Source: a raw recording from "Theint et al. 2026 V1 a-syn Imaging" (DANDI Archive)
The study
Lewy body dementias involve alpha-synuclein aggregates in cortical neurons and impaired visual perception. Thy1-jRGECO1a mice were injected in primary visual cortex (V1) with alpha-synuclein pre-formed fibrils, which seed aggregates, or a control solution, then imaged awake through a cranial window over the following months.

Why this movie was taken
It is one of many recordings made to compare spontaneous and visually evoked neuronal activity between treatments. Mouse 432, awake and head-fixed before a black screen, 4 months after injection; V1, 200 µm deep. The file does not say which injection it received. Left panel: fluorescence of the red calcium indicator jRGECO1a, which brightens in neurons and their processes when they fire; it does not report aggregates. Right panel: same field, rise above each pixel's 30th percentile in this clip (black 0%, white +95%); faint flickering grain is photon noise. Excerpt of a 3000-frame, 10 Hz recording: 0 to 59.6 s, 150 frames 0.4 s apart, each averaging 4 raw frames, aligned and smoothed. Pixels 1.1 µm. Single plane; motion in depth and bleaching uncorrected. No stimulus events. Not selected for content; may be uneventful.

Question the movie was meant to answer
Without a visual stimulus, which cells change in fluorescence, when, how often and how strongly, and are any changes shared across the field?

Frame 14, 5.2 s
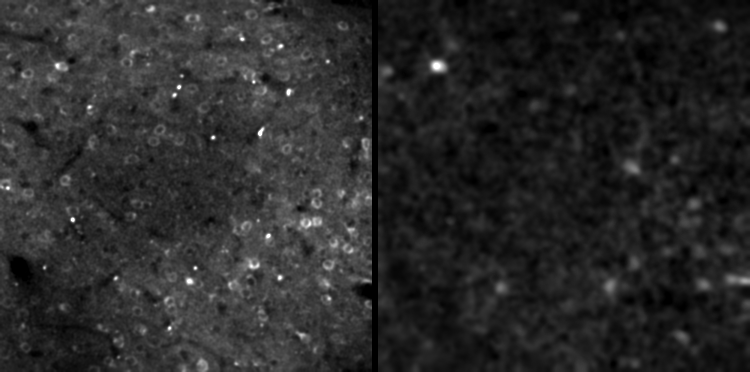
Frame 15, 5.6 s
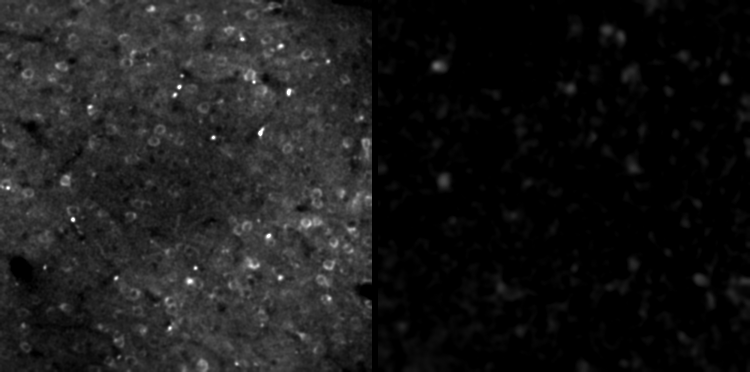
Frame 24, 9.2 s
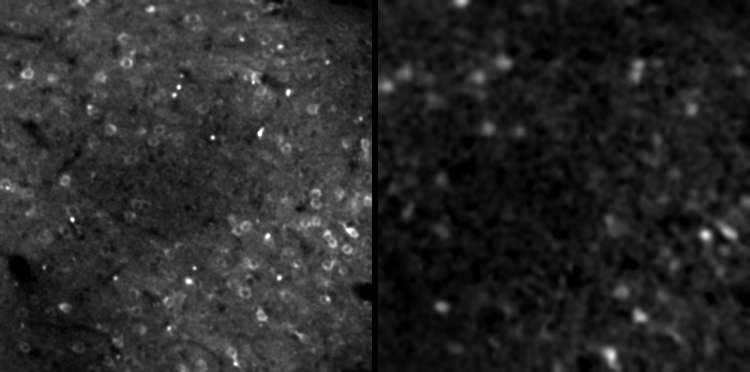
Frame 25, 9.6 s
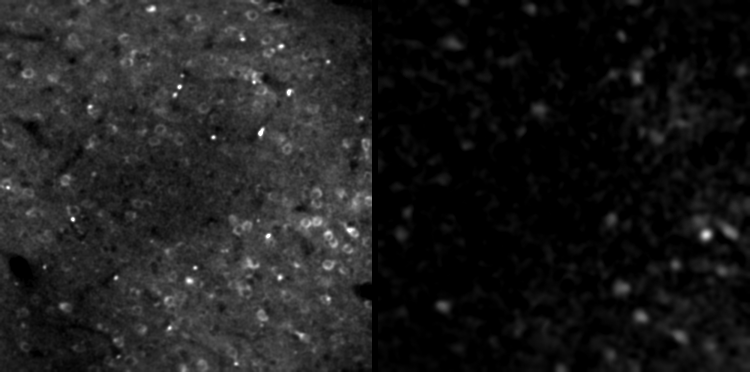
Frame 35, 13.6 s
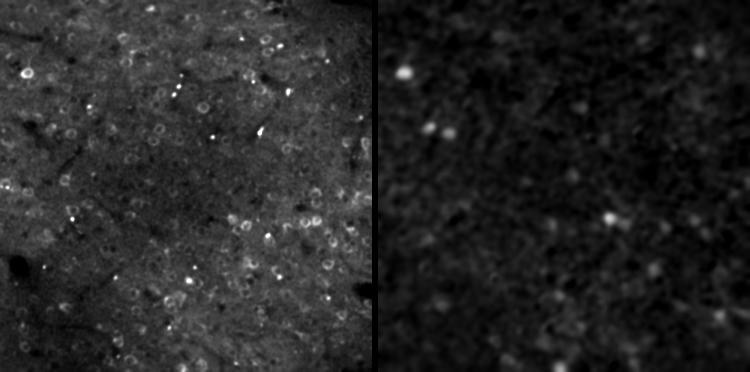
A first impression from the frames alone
One neuron repeatedly co-fires with the soma above it but hardly with the neuron it touches. The two somata raised together at 4.8, 10.0 and 19.6 s appear to be the same two cells each time, one above the other. The lower one seems to be the side-cluster neuron that later peaks at 48.4 and 57.6 s. Its touching partner is closer still, yet leads at other times (40.8, 42.4 and 56.0 s). The upper cell also fires without the lower at 23.6 s, and the lower without a matching strong signal above at 48.4 s, so blur between them is not enough. In other visual cortex studies, excitatory neurons wire selectively into fine subnetworks among neighbours. Shared input that skips the nearest cell would fit that, but this is inference from three coincidences.

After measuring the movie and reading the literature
Three shared flashes of neighbouring neurons, possibly chance
A mouse visual-cortex neuron brightened in the same instant as a cell 19 µm away in 3 of its 14 events, all in the first 20 seconds, which is too few to tell a real partnership from coincidence.

First, what cannot be settled: the full recording, native timing, tuning of these cells and their wiring were unavailable, and a minute has little power. Three shared events added to otherwise independent traces would be detected only a third of the time.

What is seen is simple. An upper cell U and a lower cell B, 19 µm apart, brighten in the same frame at 4.8, 10.0 and 19.6 s, while A, which touches B, does not peak in those frames. They are the same cells each time. Light does not leak between them, because the rise falls almost to nothing in the gap and each fires alone elsewhere.

The count is 3 of B's 14 events, against 0.94 expected by chance (p=0.07). Over the minute U and B correlate at 0.16 (p=0.10), A and B at 0.09, and the difference is not significant at any region size or neuropil weight (p=0.25-0.45). Without the three events the U-B correlation is -0.01. U is only B's 21st best partner of 126.

Some measurements favour the first reader. In the first half minute U and B are each other's best partner of 126 (r=0.50) and U-B exceeds A-B (p=0.015), even after removing the population mean. Yet that window was chosen afterwards: corrected over near pairs, p is 0.28, and the link is gone in the second half, when U is quiet and B strongest. Without neuropil subtraction the whole-minute correlation reaches p=0.014-0.028.

A is not plainly skipped. It peaks one frame after all three coincidences, a post hoc result, and is raised together with B at 42.0 s, between the stills. Overall A-B timing is nonetheless at chance. Averaging to 0.4 s could hide the true order.

Similar pairs occur in three of four other recordings. In this field close pairs show no excess of shared peaks (3 of 120, 1.6 expected), but in those three they do, so real local co-activity exists in the dataset.

I favour coincidence, at about 70%, over shared input. The mechanism is untested. The source paper was unreadable. The nearest opened study, PMC4338011, already reports weak, slightly distance-dependent correlations in awake V1 (mean 0.023; ours about 0.02), and similarity-based wiring beyond proximity is published (PMC10054929). What remains new is one anecdote.

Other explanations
1. Shared input or a subnetwork joining U and B but not A, active early (about 18%). For: the 0-30 s results above. Against: gone in 30-60 s while B has its largest events; no whole-clip difference from A-B; one 60 s plane. Correlation could not show wiring even if real.
2. Brief state-driven co-activation across the field (about 10%). For: 123 of 8001 pairs share ≥3 peaks against 69.5 expected; neuropil is 3-10% up at the three frames. Against: subtracting the population mean leaves 0-30 s U-B at 0.48. No behaviour record available.
3. Optical spillover or in-plane motion (about 2%): contradicted by the dark gap and by solo events. Motion in depth cannot be excluded but would not spare A selectively without further assumptions (inference).
4. Different cells at the three times: excluded by the images.

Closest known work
Nearest opened: PMC4338011 (passages): spontaneous calcium correlations in awake mouse V1, mean r=0.023 over 26,350 pairs, slightly higher for close pairs (distance r=-0.061). Same: weak average pair correlation (our field about 0.02). Differs: population statistics, no neighbour-skipping triplet.
PMC8376248 (passages): awake V1 L2/3 ensembles; pair links judged against circular-shift surrogates at 95%. Same kind of test; our peak version (p=0.07) would not pass. 
PMC10054929 (preprint, passages): similarly tuned V1 neurons are preferentially connected beyond axon-dendrite proximity; the principle invoked is already published, from synapses and tuning not measured here.
PMC8643497 (passages): fibril-seeded mice, S1; pair correlations unchanged when stationary, raised with whisking.
PMC3794294 (passages): V1 correlation structure in 3D; context.
PMC10774145 (not opened; abstract): photostimulation effects depend on distance and tuning.
Left as new: only this one anecdotal triplet; no new rule.

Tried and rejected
Tests the claim needs and could not get: the full 3000-frame recording, native 10 Hz timing, tuning in evoked sessions at this depth, behaviour, paired recording. 
Could processing produce it? Averaging four raw frames (0.4 s) merges firings up to 0.4 s apart and so could make 'simultaneous' or split U/B from A by one frame; the 60 s excerpt and the still sheet (which left out 42.0 s) could shape the impression of selectivity. Single-plane imaging leaves depth motion uncorrected. In-plane motion and spillover do not explain the U-B events. The display clips up to 86% of B and 70% of A pixels at their brightest, none of U. 
Withdrawn from my first version: 'usually' for A firing around B (not above chance), 'not exceptional in the first 30 s' (U-B ranks 3rd of 120 near pairs), and the rank of 33. 
Other post hoc findings not pursued: A→B lag; B with the soma above U, r=0.24, p=0.03. 
Sensitivity: the pipeline finds excess near co-activity in three other movies, but power for three shared events is only 0.33.

